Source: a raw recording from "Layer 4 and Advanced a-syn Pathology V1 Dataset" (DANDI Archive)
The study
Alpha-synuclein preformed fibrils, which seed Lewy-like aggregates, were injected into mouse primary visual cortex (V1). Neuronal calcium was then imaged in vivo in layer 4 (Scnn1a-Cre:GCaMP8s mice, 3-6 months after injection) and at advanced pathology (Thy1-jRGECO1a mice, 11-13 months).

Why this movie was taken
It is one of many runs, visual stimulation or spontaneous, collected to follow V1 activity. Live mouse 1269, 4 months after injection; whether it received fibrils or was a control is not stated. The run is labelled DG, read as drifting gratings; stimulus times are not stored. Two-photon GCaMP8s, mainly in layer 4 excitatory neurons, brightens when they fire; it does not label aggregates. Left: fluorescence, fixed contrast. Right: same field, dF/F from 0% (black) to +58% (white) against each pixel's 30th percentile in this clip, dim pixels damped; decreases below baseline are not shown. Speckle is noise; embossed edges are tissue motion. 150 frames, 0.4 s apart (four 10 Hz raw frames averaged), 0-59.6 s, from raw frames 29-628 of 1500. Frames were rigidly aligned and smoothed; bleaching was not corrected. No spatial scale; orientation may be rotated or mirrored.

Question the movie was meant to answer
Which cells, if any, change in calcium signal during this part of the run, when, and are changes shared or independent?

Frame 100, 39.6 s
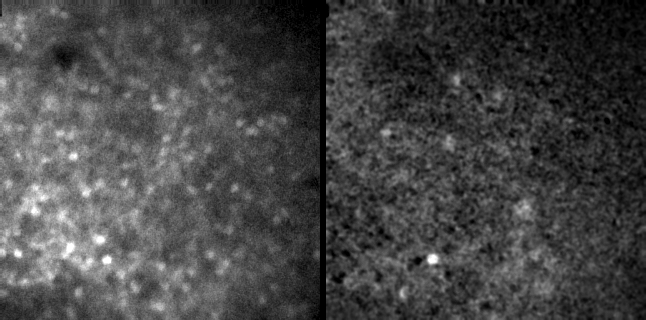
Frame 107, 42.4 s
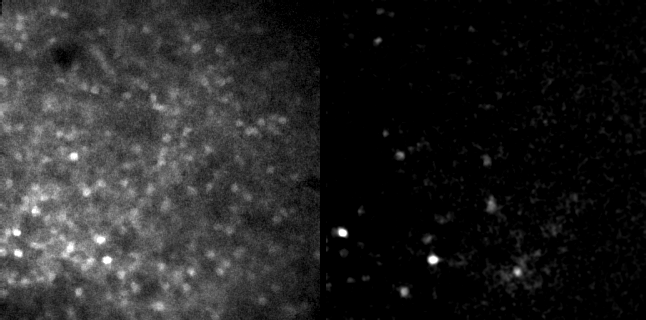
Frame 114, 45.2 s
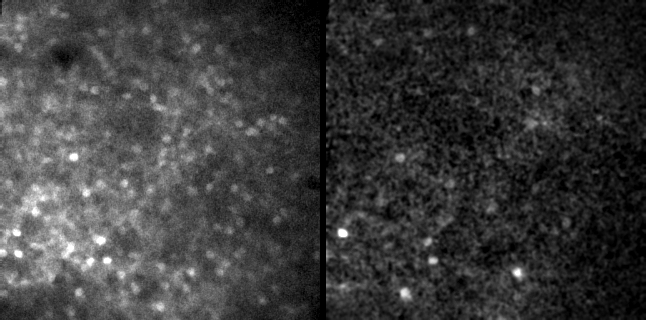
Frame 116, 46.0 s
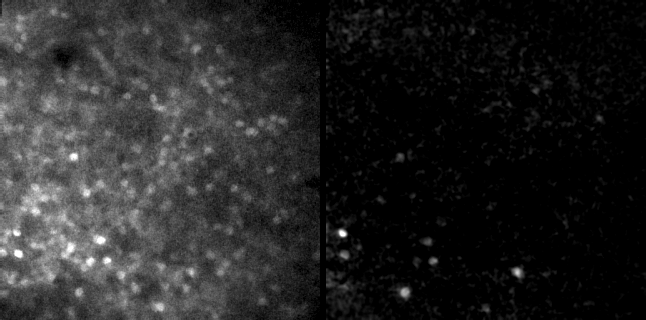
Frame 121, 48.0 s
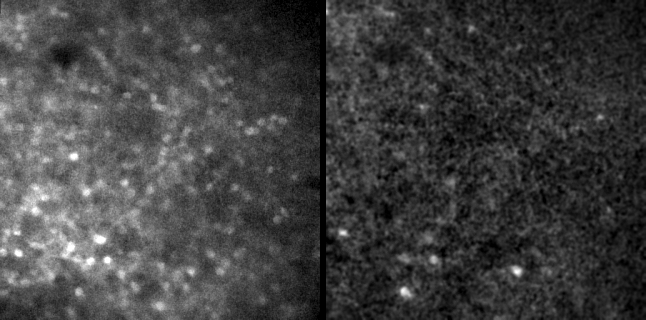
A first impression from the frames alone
Successive cycles of the diffuse signal recruit largely different sets of neurons. Seen: new somatic onsets fall into spells separated by field-wide troughs. The margin, edge and vessel-side cells come on at about 39.6-42 s. The soma beyond the cluster strengthens at about 44-45 s. Vessel-side and middle cells appear at 48.4-50 s. The cluster soma and touching pair fire at 52-53.6 s, and the far soma at 56 s. Inference: if each cycle were one grating presentation, different orientations would recruit different tuned cells, giving a shared temporal envelope with cell-specific membership. This would reconcile the clustered onsets with the individual time courses. Some cells (edge, below the cluster, beyond the cluster) span several cycles and do not fit simple tuning. Chance grouping and brain state are alternatives.

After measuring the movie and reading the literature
Neurons switch on in volleys with field-wide brightening
In one recording labelled as visual stimulation, 34 of 36 neuron switch-on events in its last third came while the whole field was bright, and mostly different cells switched on each time, but no more differently than chance predicts, and a visual cause is unproven.

What is missing comes first. Whether these cycles are grating presentations, and whether tuning chooses the cells, could not be tested: there is no stimulus log, behaviour record or full-length run. Two tests I could add weakened the stimulus reading. Allowing for the search over periods, the 4 s field rhythm in this movie has p 0.11. Keeping volleys whole, onset locking to 4 s has p 0.098, and other periods fit about as well.

What is seen is solid. Diffuse fluorescence swings by about 15% across the field, with troughs about every 4 s after 28 s. Somatic onsets come in volleys (Fano 2.31 against 0.98), and 34 of 36 in the window fall in the bright phase, which holds 56% of frames (raster-shift p 0.04). The same pipeline on 240 off-cell spots yields 1 onset against 85 on cells, so imperfect background subtraction is not the source, although cell spots were partly chosen for being active. Residual lateral motion is below 0.7 px. Averaging and display scaling are unlikely to create the cycles; the dF/F panel only deepens the troughs.

The different sets are largely what sparse activity gives. In five cycles 26 of 30 starting cells start once only; 4 repeat where random drawing predicts 5.6. Over the whole clip neighbouring cycles share more starting cells than chance (8 against 3.8), and 10-15 of the 19-29 active cells are also active in the next cycle. Several named cells belong to more than one cycle: the far soma starts at 52.4 and 56.0 s, one of the touching pair at 48.0 and 52.0 s. The 44 s cycle starts one cell.

Other movies divide on the cause. Four seconds is the leading period in three of four grating runs and neither spontaneous run, but only run 750 survives correction (p 0.002). Clustering and coupling to the field appear in all five other movies, including both spontaneous ones, so coupling does not need a stimulus. I put grating pacing at about 50% and brain state or movement at about 40%; the largest volley coincides with an embossed, motion-affected frame.

The general picture is known: coherent, visually driven neuropil with less reliable somata in mouse V1 layer 2/3 (PMC5519560). What remains new is only a count in one layer 4 movie. Injection status is unstated, so nothing follows about alpha-synuclein.

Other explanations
1) Brain state, movement or spontaneous population events (about 40% for the pacing). For: both spontaneous movies have comparable field swings, clustered onsets and coupling; the largest volley, 39.6-41.6 s, includes a motion-embossed, low-sharpness frame at 40.8 s. Against: neither spontaneous movie peaks at 4 s.
2) Chance draw from sparse cells explains the different sets (about 65% sufficient). For: 4 of 30 repeats against 5.6. Against: over the whole clip sharing is not random: high between neighbours, low at a distance, which fits bouts lasting several cycles rather than one tuned response per cycle.
3) Optical, haemodynamic or axial-motion origin of the field signal (about 10%). For: near-uniform gain, sharpness co-varies. Against: gain differs regionally, 0.83-1.14; off-cell ROIs show no matching onsets.
4) Incomplete neuropil subtraction (about 5% as main cause): control ROIs give 1 onset against 85.
5) Additive screen-light leak (about 3%): modulation is mainly proportional.

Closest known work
Nearest: PMC5519560 (opened in passages): two-photon mouse V1 layer 2/3 with gratings; neuropil coherent across the field, visually driven and more reliable than neighbouring somata, stimulus-independent neuropil fluctuations also coherent. Same: shared field signal with sparser, less reliable somata. Differs: layer 2/3, OGB/GCaMP6s, known stimulus. Left as new: only the layer 4 GCaMP8s setting and the per-cycle count of starting cells in one movie.
PMC8376248 (opened in passages): layer 2/3 visual cortex ensembles in spontaneous and grating-evoked activity, some stable, some transient. Differs: days to weeks, not seconds.
PMC8643497 (opened in passages): striatal fibrils, layer 2/3 somatosensory cortex, raised activity and synchrony. Differs in area, layer, stimulus; our mouse's treatment is unknown.
PMC7092962 (search opening only): V1 responsiveness and selectivity by depth to layer 4; no per-cycle membership analysis.

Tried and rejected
A check discarded: intensity conversion applied twice to an overwritten file; redone in a check. First onset detector gave 298 negative against 345 positive steps; replaced. The time-reversed control in a check equals the positive count by construction and is uninformative. In a check onsets in both spontaneous movies also passed a 4 s phase test (p 0.02, 0.01), so that per-cell test is too lenient; with the stricter detector they did not. Onset 4 s locking in 750 is not significant with the stricter detector (p 0.14). Diffuse spatial map per cycle: within-cycle r -0.53 to 0.76 against 0.17 between cycles; inconsistent, dropped. Recurrence null re-run with more swaps: 750 and 066 keep some excess concentration (sum of squares p 0.007, 0.03), 065 does not; not claimed. Adjacent sharing above null also in 955 and 990 (p 0.01, 0.003), not in 750, 066, 069.
Cannot be run: alignment to stimulus log; full 1500-frame run; running or pupil regressors.
Processing: averaging four 10 Hz frames strongly attenuates breathing-range signals that could alias to 0.25 Hz (inference from the filter), so aliasing is an unlikely cause of a 15% swing. The dF/F panel (30th percentile, decreases hidden) exaggerates troughs to black, but the cycles are in the fluorescence panel, on which all traces were measured. Rigid alignment leaves axial motion uncorrected. The excerpt limits cycles to about 15 and cannot settle recurrence.

